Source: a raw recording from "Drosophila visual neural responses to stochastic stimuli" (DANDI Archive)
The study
The authors changed ion channel expression in single cell types of the fly motion-detection circuit and imaged neurons by two-photon microscopy during visual stimulation, to ask how input timing sets speed tuning. T4 (light edges) and T5 (dark edges) are direction-selective; Mi1 is an excitatory input to T4.

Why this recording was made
It is one of many, from several flies including genetic controls. This living female overexpresses the potassium channel slowpoke in Mi1. GCaMP6f in T4 and T5 brightens as calcium rises. Left: fluorescence, fixed contrast. Right: dF/F against each pixel's 25th percentile in this clip, from -42.9% (black) to +333.9% (white), dim pixels damped. The clip covers 0 to 59.69 s, the first 780 of 12762 raw frames, 4 averaged per frame (about 0.31 s), so faster changes are blurred. The rate used is 13 Hz; a 3 Hz header is taken to be an error. Stored frames appear already motion-corrected, so black margins and jumps may be artefacts; stripes or uniform flicker are probably stray stimulus light. The session included isolated bars, but what was shown in this clip and when is not stored. Scale and orientation are unknown. The clip was not chosen for its content and may be uneventful.

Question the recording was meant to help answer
How do T4 and T5 respond to visual stimuli when Mi1 carries extra slowpoke?

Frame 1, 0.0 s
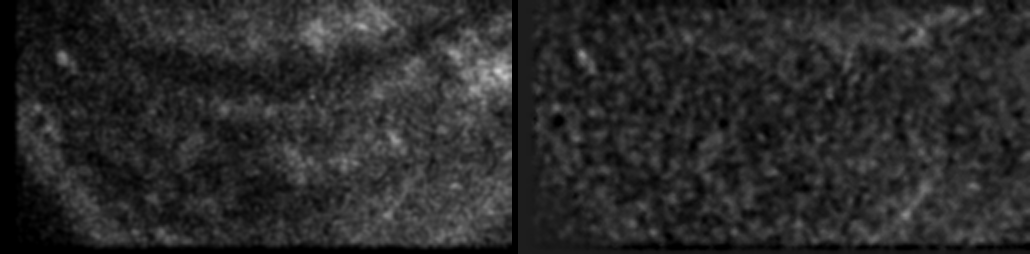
T4 and T5 neurons show at most a weak calcium rise here. Fluorescence in the part of the upper band away from the tissue edge and in the far lower corner is about 25 to 45% above this clip's resting level, while the edge band and most of the neuropil are nearer to it. These are the fly's first strongly direction-selective cells. In other work, T4 dendrites in the medulla compare inputs from neighbouring points, including fast cholinergic Mi1, flanked by other excitatory and inhibitory inputs, while T5 does the same in the lobula with a separate set of Tm inputs [PMC6338461]. Both send axons to the lobula plate, where four layers each carry one motion direction.

Slowpoke is a calcium-activated potassium channel, so extra copies in Mi1 should hasten repolarisation and perhaps shorten or shrink its signal. That could shift T4's speed tuning and leave T5, which lacks direct Mi1 input, as a partial internal comparison.

Baseline GCaMP6f outlines broad curved bands of labelled neurites separated by a darker strip, probably layered optic-lobe neuropil; I cannot assign layers or tell T4 from T5, since both carry the indicator. One frame cannot show whether the weak rise is starting or ending, and without stimulus timing it cannot be credited to slowpoke.

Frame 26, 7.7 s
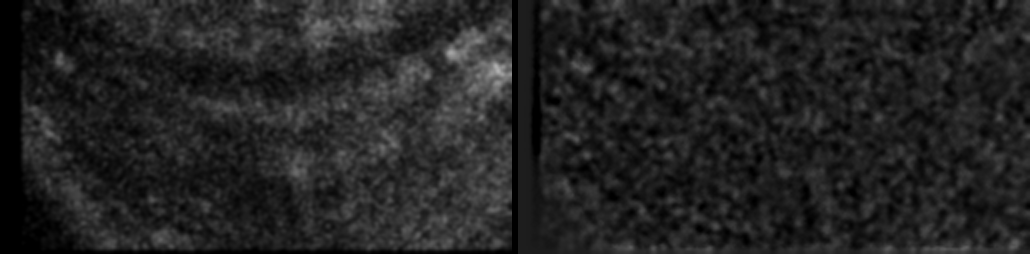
T4 and/or T5 neurites give a short, weak response at the very start and then rest until 7.7 s. At 0.3 to 0.6 s the upper band away from the tissue edge rises by about 60%, and the far lower corner and the oblique band beside it by about 25 to 50%. A thin oblique process in the far lower neuropil is clearest at 0.3 s and has gone by about 0.6 s. Most of this is over by 1.2 s, and by 2.5 s every band is near baseline. The edge band hardly changes, so light spread evenly over the field cannot explain it. The tissue moves little, so drift is a poor explanation for the regional rise, although one thin process could still have crossed the focal plane. The start of the stimulus or of scanning could have driven these cells; the timing is not stored.

The silence that follows is plausible. In other work, glutamate from Mi9 in darkness shunts T4's excitation until light releases it [PMC8891015], and both types respond weakly without motion in their preferred direction. Probably no effective moving stimulus reached the imaged cells, though responses much shorter than a frame could be diluted. It still says nothing about slowpoke in Mi1.

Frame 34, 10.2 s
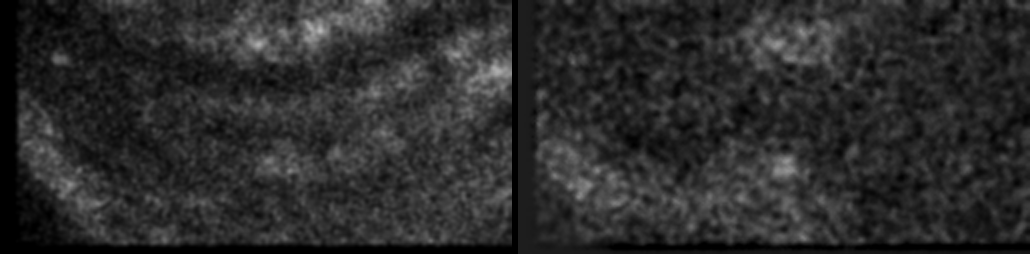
Groups of T4 and/or T5 neurites now raise their calcium together over more than a second. Weak rises begin at about 8.3 to 8.9 s in the upper band and lower neuropil. A lower cluster peaks weakly, near 40%, at 9.2 s and is fading by 10.2 s, when a compact spot further from the tissue edge is raised. The upper band builds in the same sense: its near-edge part is up by 40% at 9.5 s, and a site further along gains 76% by 10.2 s. The band along the tissue edge climbs from 9.8 s. The far side stays near baseline, which argues against stray light as the cause of these patches.

Such restricted activation fits the retinotopic map, with a stimulus exciting only columns that view it; separate patches could be dendrites and axon terminals of linked cells. The build-up is slower than GCaMP6f's own rise, so input is probably sustained or cells are recruited in turn. The shift away from the edge in both bands favours recruitment, though the steps are weak.

The edge band's own peak brightens by about two thirds while staying in place, so movement explains it poorly. Neither T4 versus T5 nor a slowpoke effect can be separated here.

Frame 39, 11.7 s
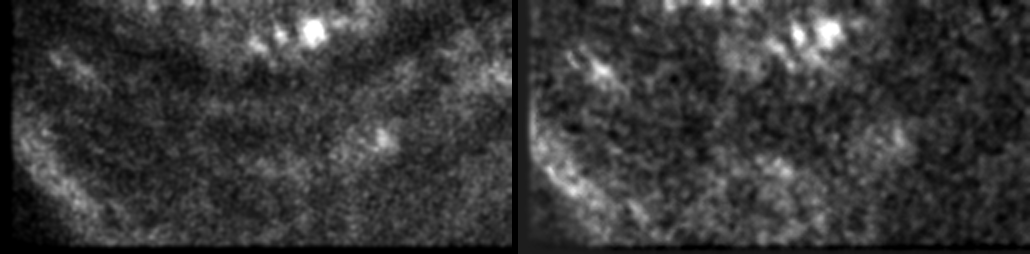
Individual T4 or T5 neurites now drive their calcium well above the diffuse rise seen earlier. The upper band holds a modest glow until about 11.1 s. Two compact spots then brighten steeply by 11.4 s, and a third joins beside them by 11.7 s, when the strongest approaches the top of the dF/F scale. An oblique patch of neurites on the edge side, next to the small spot, also lights up, rising by about 150% at 11.7 s, and the edge band has more than doubled. Such discrete sites are probably terminals or dendrites of strongly excited cells; sharp dark gaps and staggered onsets argue against stray light, and the tissue moves far too little to produce them.

In the lower neuropil, activity passes from the earlier compact spot, which fades, to a neighbour further from the edge that rises from about 11.1 s and is nearly doubled by 11.7 s. That would fit a moving stimulus reaching new columns, although two sites cannot establish a direction. If some of these cells are T4, extra slowpoke in Mi1 has not silenced them; T5 alone could explain the response equally well.

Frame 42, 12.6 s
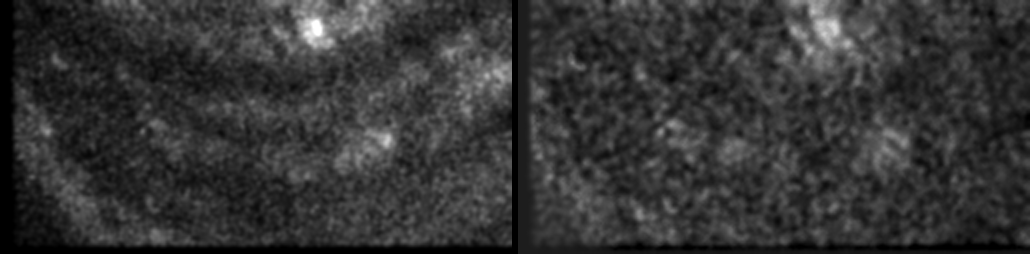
Calcium activity in T4 and/or T5 passes along an oblique path of neurites on the edge side, the clearest sign so far of neighbouring cells being recruited in turn. The patch that peaked at 11.7 s has lost about half its signal by 12.0 s, when a site deeper in the neuropil peaks. By 12.3 s activity has made a shorter step inward, and it is weak by 12.6 s. The first step is more than ten times the tissue drift, so movement is an unlikely cause. A bar or edge sweeping across the retinotopic map would produce this sequence, though its direction in visual space remains unknown.

A second lower site, further from the tissue edge, peaks at about 12.3 s with its fluorescence roughly doubled. In the upper band, the strongest site stays near the top of the scale at 12.0 to 12.3 s while its neighbours fade, then starts to fall by 12.6 s. That is compatible with GCaMP6f clearing as input weakens. The edge band falls from its 11.7 s peak to less than half by 12.6 s. Without stimulus timing or a control, neither the speed nor the decay reveals a slowpoke effect.

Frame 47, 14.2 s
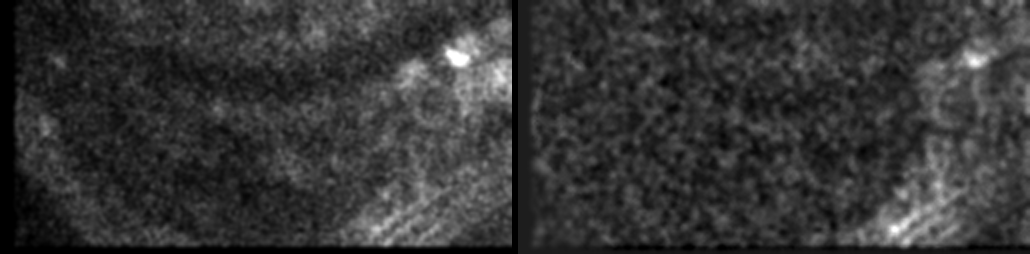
T4 and/or T5 activity shuts off in one set of columns and starts in another. The strong upper-band site is still about twice its resting level at 12.9 s, half that rise by 13.2 s, and close to rest by 13.8 s. As it fades, a bundle of oblique neurites in the far lower corner gains calcium, already up by about 65% at 13.2 s and 140% by 14.2 s. A compact site further up that side rises modestly from 13.5 s and then sharply between 13.8 and 14.2 s, with a weaker rise in the tissue between.

This side was near baseline at 10.2 s, so its cells were responsive but probably not yet driven. A stimulus reaching a new part of the retinotopic map, or a separate one, would explain the switch. The bundle leads by roughly 0.7 s, far longer than conduction along one fly axon should take, so different cells are probably recruited in turn, although early activity may be too weak to see at the upper site.

The rise stays local, arguing against stray light; jitter between the averaged frames may have multiplied the parallel lines. Any slowpoke effect remains unreadable.

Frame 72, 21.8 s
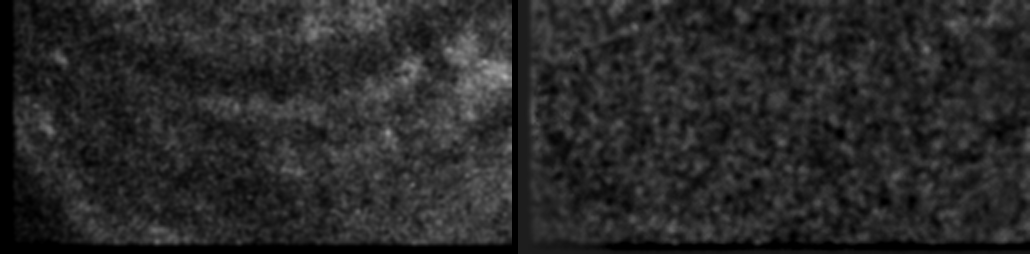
T4 and/or T5 neurites on the far side reach one of their strongest responses and then fall silent. At 14.5 to 14.8 s the oblique band there holds several sites near the top of the dF/F scale, with fluorescence up by about 160 to 200%. The site nearer the field's border leads by about one frame, and its inward neighbours follow, so activity spreads along the band into new columns. The lower-corner bundle has already peaked at 14.2 s. At 14.8 s a thin curved process runs from the bundle toward the bright sites, probably axons or main branches serving them, so the two may belong partly to the same cells.

Both regions decline from 15.1 s, have lost more than half by 15.4 s, and are close to rest by about 16.3 s. This is compatible with GCaMP6f clearing calcium once synaptic drive stops. The neuropil then stays quiet to 21.8 s, suggesting a pause between stimuli or one outside these receptive fields.

Dim and bright tissue alike remain slightly above their level of the first 8 s, by a similar absolute amount, so stray display light explains this better than lingering calcium. The shutdown cannot be credited to slowpoke.

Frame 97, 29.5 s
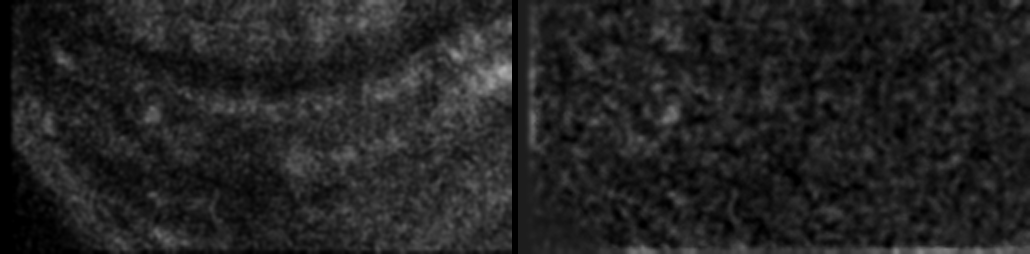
T4 and/or T5 neurites respond in an ordered sequence after the long quiet. From 23.4 to 24.0 s a near-edge part of the upper band and an oblique patch beside the small spot rise. Activity reaches a site deeper in the lower neuropil at 24.3 s, a third at 24.6 s, and a central patch that peaks sharply at 24.9 s, up by 170%. This repeats the edge-side path taken at 11.7 to 12.3 s and extends it inward. The upper band follows in parallel: its near-edge cluster peaks at 24.9 s, a site further along at 25.5 s, and the far oblique band is weakly raised by 26.2 to 26.8 s. One bar or edge crossing columns in two matched retinotopic maps would produce this order, although the maps could also be dendrites and terminals of linked cells.

The central patch falls steadily from 24.9 s, is at less than half by 25.8 s and is near baseline by 26.8 s. The tissue drifts very little, so movement cannot produce these steps.

A site on the same lower path brightens weakly at 29.5 s for one frame; brief input or a slight focal change could explain it. The direction in visual space and any slowpoke effect remain unknown.

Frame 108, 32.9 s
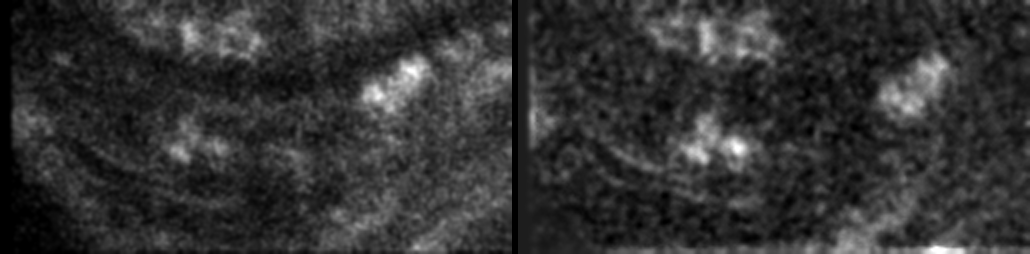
T4 and/or T5 neurites in at least three regions now raise their calcium within a few tenths of a second. After faint upper-band activity around 30.8 to 31.4 s, dF/F is nearly flat at 32.3 s. The far side leads: at 32.6 s a thin oblique process in its lower corner and the oblique band above it are both up by about 40%. By 32.9 s the oblique band has more than doubled, and a broad upper-band patch and a compact lower cluster on the other side have joined. The corner also led the band at 13.2 to 14.2 s, so this order may be how stimuli enter this part of the map. Onset is faster than the gradual build-up near 9 s, so strong drive probably reached these cells. Quiet tissue between the patches argues against stray light.

An extended stimulus, or several at once, could drive separate columns; linked dendrites and terminals could account for some of the pairing.

Thin curved processes also appear near the lower cluster. The resting texture of the far neuropil is unchanged and the tissue does not drift, so they may be active neurites, though a local focal change is possible. Extra slowpoke in Mi1 has not prevented abrupt responses, but T5 alone could produce them.

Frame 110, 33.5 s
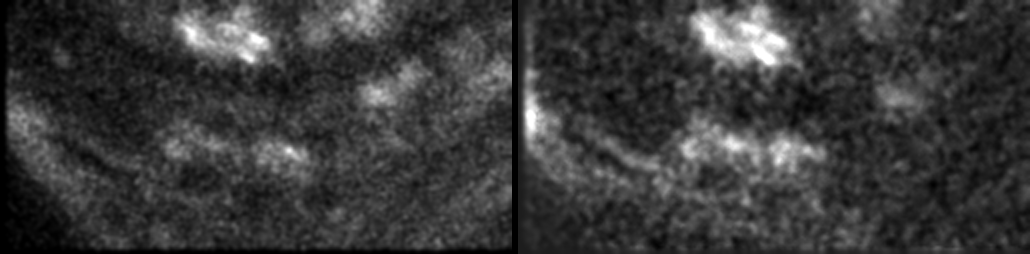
T4 and/or T5 activity is moving between columns: one group loses its drive while others are still gaining calcium. The oblique band holds its peak through 33.2 s and has lost about 40% of it by 33.5 s, compatible with GCaMP6f clearing once input stops. The upper-band patch keeps rising over the same 0.6 s to about three times its resting level, with several small sites near the top of the dF/F scale, probably strongly driven terminals or dendrites.

In the lower neuropil, the first cluster stays raised as a neighbour further inward doubles from 33.2 s. The upper band gains a weaker site on that same side at 33.5 s. Parallel recruitment in two bands would fit a stimulus crossing matched retinotopic maps, though two steps cannot establish motion.

The band along the tissue edge also climbs, by about 60% at 33.5 s, while its peak keeps its position, so it is probably responding too. Some thin processes blur, so a local focal change could exaggerate new sites, but opposite changes in separate patches are hard to explain that way. Slowpoke's effect stays unreadable.

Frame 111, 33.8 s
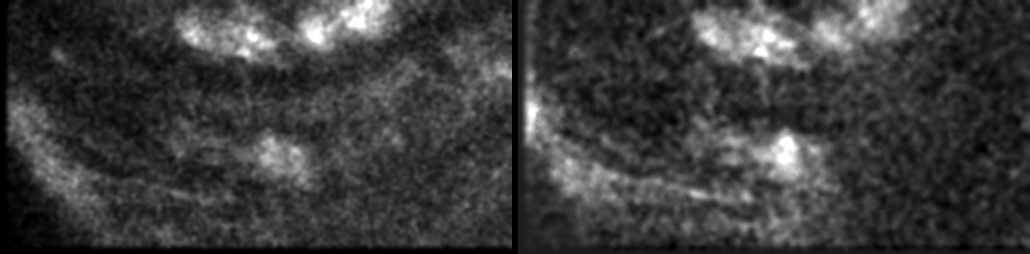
T4 and/or T5 activity keeps moving through the columns, and both bands now pass it on in step. In the lower neuropil the first cluster loses roughly 40% of its signal between 33.5 and 33.8 s, while its inward neighbour gains a bright core. In the upper band the strong patch starts to dim as two sites on that same side climb to about three times their resting level. This parallel hand-off strengthens the earlier idea of one stimulus crossing two matched retinotopic maps, perhaps at dendrites and terminals of linked cells, although its direction in visual space stays unknown.

The new upper sites are bright in raw fluorescence but more moderate in dF/F, probably because densely labelled neurites there give a high baseline. The oblique-band patch has gone, so its drive ended separately. The edge band has more than doubled while staying in place, so its cells are probably being driven as well.

The thin process by the edge sharpens and shifts, so local movement may add a little, but the tissue as a whole holds still and neighbours change oppositely in both bands. A slowpoke effect remains unreadable.

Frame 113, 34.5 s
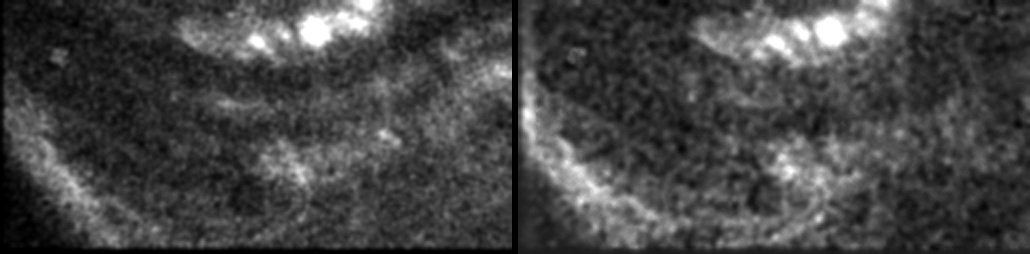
T4 and/or T5 activity keeps travelling away from the first patches in both bands. In the upper band the older patch dims, leaving a few small bright spots, while the farthest site is at its peak around 33.8 to 34.5 s and a compact site beside it reaches the top of the scale by 34.2 to 34.5 s. In the lower neuropil the bright inward cluster peaks at 34.2 s and then falls, as the next site further inward jumps from about 30% to 85% above rest by 34.5 s. The parallel hand-off therefore continues, which strengthens the idea of a stimulus crossing two matched retinotopic maps.

The upper order is not a strict sweep, because the farthest site rises about one frame before the compact one. Different cells, or compartments with different calcium handling, could explain this. Such focal calcium probably marks terminals or dendrites of one or a few cells, or several tightly packed ones.

The edge band peaks now, nearly tripled, with its position fixed; it also rose alongside these upper and lower sites at 10 to 12 s, so it probably belongs to the same response. Thin curved processes reappear, but the far neuropil's resting texture is unchanged, so a general focal shift is unlikely. A slowpoke effect remains unreadable.

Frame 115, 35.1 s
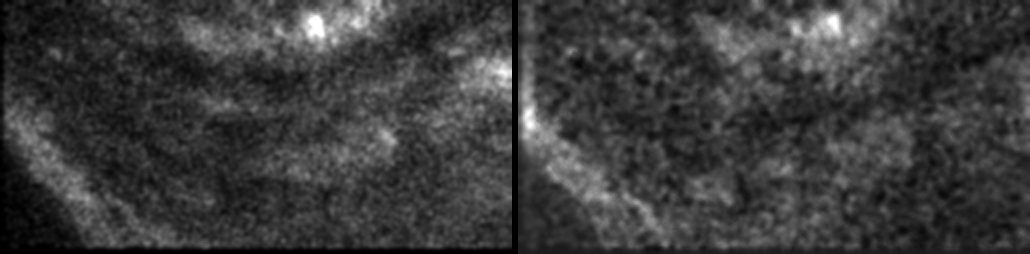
T4 and/or T5 neurites are losing their drive, which begins to close the response that started near 32.6 s, but the regions shut down in turn. In the upper band the older patch has dropped by 34.8 s, whereas the compact site beside it stays at the top of the scale and only shrinks and dims by 35.1 s. Its input probably ended later, though higher peak calcium or slower clearance would also prolong it, and clipping of the signal hides its true peak.

The bright lower cluster sinks from more than double to about 30% above rest. The site further inward is still active: it peaks at 34.8 s, about 90% above rest, and remains near 65% at 35.1 s. Activity has thus moved on through the lower columns before fading. The edge band also declines, from nearly triple to about double its resting level.

The thin curved processes vanish again. The compact site holds its position while its neighbours dim, the tissue does not drift, and the far neuropil keeps its resting texture, so a real loss of calcium explains most of the fading. This offset timing cannot be tied to slowpoke.

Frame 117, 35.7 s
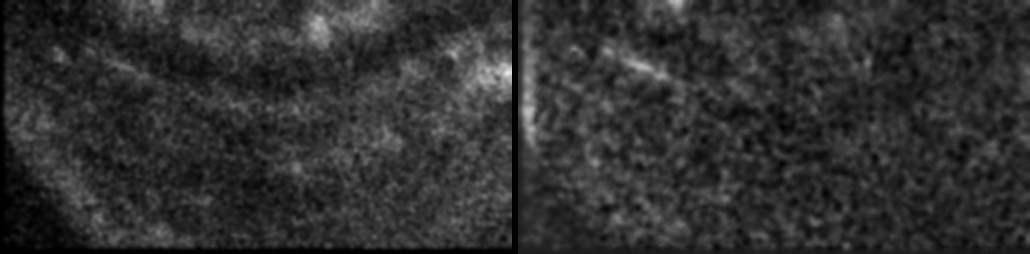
T4 and/or T5 neurites in the upper band are returning toward rest but have not reached it. The last compact site falls from about three times its resting level at 35.1 s to roughly 75% above rest at 35.7 s. It keeps its position as it dims, so loss of calcium explains the fall better than movement. A halving time of about half a second fits GCaMP6f clearing once synaptic drive stops. The inward lower site is down to about 30% above rest, and the edge band, at about 50%, is falling with them. Their shared decline supports one response ending rather than separate focal changes.

A thin oblique process beside the upper band becomes visible at 35.4 s and sharper by 35.7 s. It may have come into view through a slight local focal change, although an active axon is possible. A small new spot at the cropped margin of the upper band may be fresh activity or likewise newly visible tissue. The decay cannot be attributed to slowpoke.

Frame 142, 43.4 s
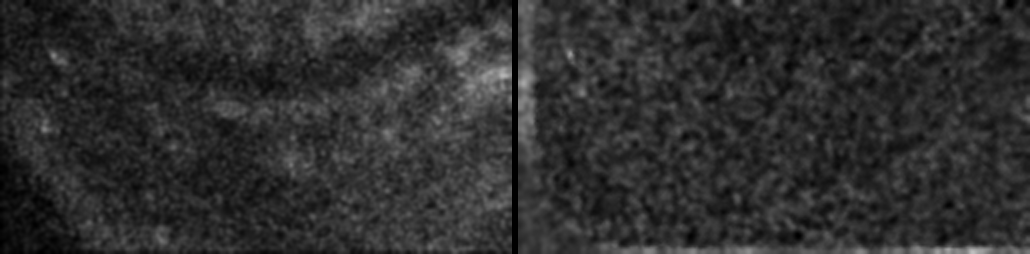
T4 and T5 neurites finish returning to rest, and no regional calcium response follows to 43.4 s. The compact upper-band site, still raised at 35.7 s, reaches baseline at about 36.6 s. The thin oblique process and the small spot at the upper margin are both gone by 36.9 s. A brief axonal transient could have ended, or the process may have left the focal plane. The signal along the frame borders is a registration artefact, not activity.

This long quiet again suggests a pause between stimuli, or stimuli outside these cells' receptive fields or preferred directions. Responses shorter than a frame could have been missed. Fluorescence everywhere settles slightly above its level at 27 to 32 s, by a similar absolute amount in the dark strip, the far neuropil and bright bands. A lasting calcium rise should scale with labelling, so stray display light is the better explanation, and the screen was probably brighter than before.

By 43.4 s an oval patch stands out along the middle band without a matching dF/F rise, so it is probably resting label. The spot near the edge is raised on and off, which is weak evidence for activity. Silence without stimulus timing says nothing about slowpoke.

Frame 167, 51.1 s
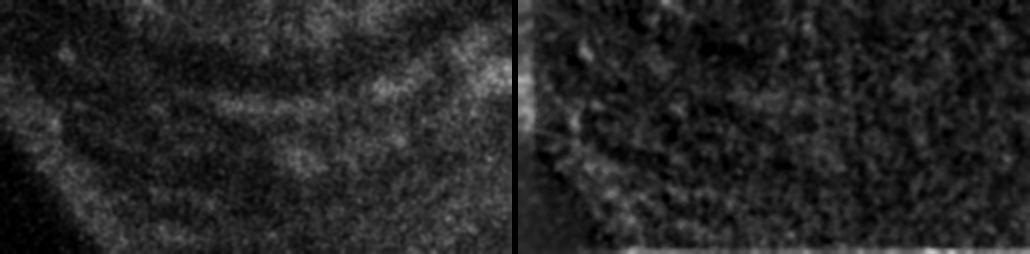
T4 and/or T5 neurites respond across much of the upper band, then return to rest. Calcium is near baseline at 45.8 to 46.2 s. The part of the upper band farther from the tissue edge starts first, nearly doubled at 46.5 s, and the near-edge part and a central patch below follow by 46.8 to 47.1 s. At 24.9 to 25.5 s the near-edge part led instead, so the upper band can be recruited in either order. A stimulus moving the other way across the same columns would explain this, although the lead here is only about one frame. By 47.7 to 48.3 s several small sites on the middle band are also raised, beyond the darker strip, as the first upper sites begin to fall. Much of the far side stays low, which argues against stray light as the cause.

At 48.6 s the upper band still holds about half its peak rise; it is near baseline by 49.8 s, compatible with GCaMP6f clearing after synaptic drive stops.

A similar upper-band and central pairing appeared at 24.9 s, strengthening the idea that these regions view overlapping parts of the visual field, or contain dendrites and terminals of linked cells. The tissue shifts slightly after 49 s, so the edge band's brief rise then is probably movement. A slowpoke effect remains unreadable.

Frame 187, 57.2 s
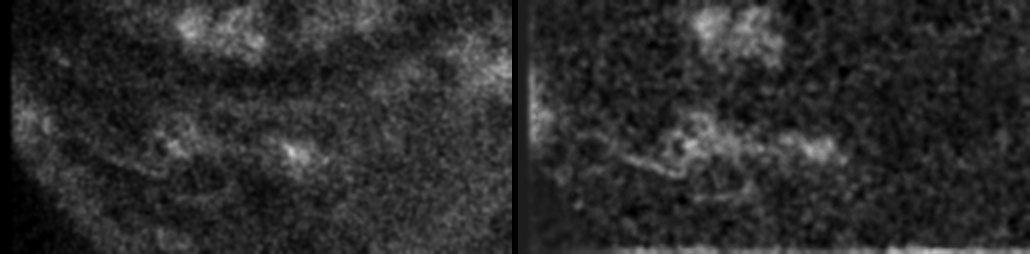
T4 and/or T5 neurites are driven again, with the upper band and central neuropil active together as at 24.9, 33.5 and 47.4 s. Calcium stays near baseline from 51.1 to 54.2 s. The near-edge part of the upper band rises weakly at 55.1 to 55.4 s, and sites in the lower neuropil nearer the edge flicker weakly between 54.8 and 56.6 s. By 57.2 s the upper band holds a cluster up by 85%, and two lower patches joined by a weaker glow are raised by 80 to 90% below it. The dark strip, the farther part of the upper band and the far side stay low, which argues against stray light.

This repeat strengthens the case for shared visual-field coverage or linked dendrites and terminals. The near-edge upper patch and these two lower patches were also early members of the response at 32.9 to 33.5 s, so a similar stimulus may be entering the same columns. The weak early rise, then a steep one, could mean a stimulus first grazing and then crossing these receptive fields.

A thin curved process running to one lower patch also appears, as at 32.9 s. The far neuropil keeps its resting texture, so it may be an active neurite, though a local focal change is possible. A slowpoke effect remains unreadable.

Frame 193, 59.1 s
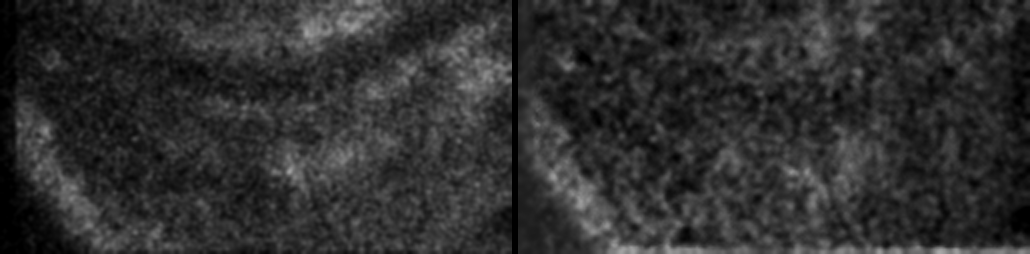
T4 and/or T5 activity passes on to new columns as the first ones lose their drive. In the lower neuropil the patch farther from the tissue edge dims by 57.5 s while its neighbour peaks, doubled; both then sink slowly as a diffuse glow to 59.1 s. In the upper band one near-edge site is brightest at 57.5 s, and the cluster fades to about 25% above rest by 59.1 s. Meanwhile two upper sites farther from the edge, silent at 57.2 s, rise by about 50% at 58.2 to 58.8 s and hold it.

The band along the tissue edge climbs over the same time, by 72% at 58.8 s, with its peak nearly doubled and the tissue hardly drifting. Movement explains this poorly, so it is probably calcium. The same order, near-edge upper cluster first and then farther sites with the edge band, occurred at 33 to 34.5 s, which favours a similar stimulus crossing the same columns again.

The lower patch's later fall weakens the idea that both regions are simply parts of the same cells, though dendrites and terminals may clear calcium differently. The thin curved process vanishes within one frame, so focus or a brief transient could explain it. With T4 and T5 unseparated, slowpoke's effect remains unreadable.

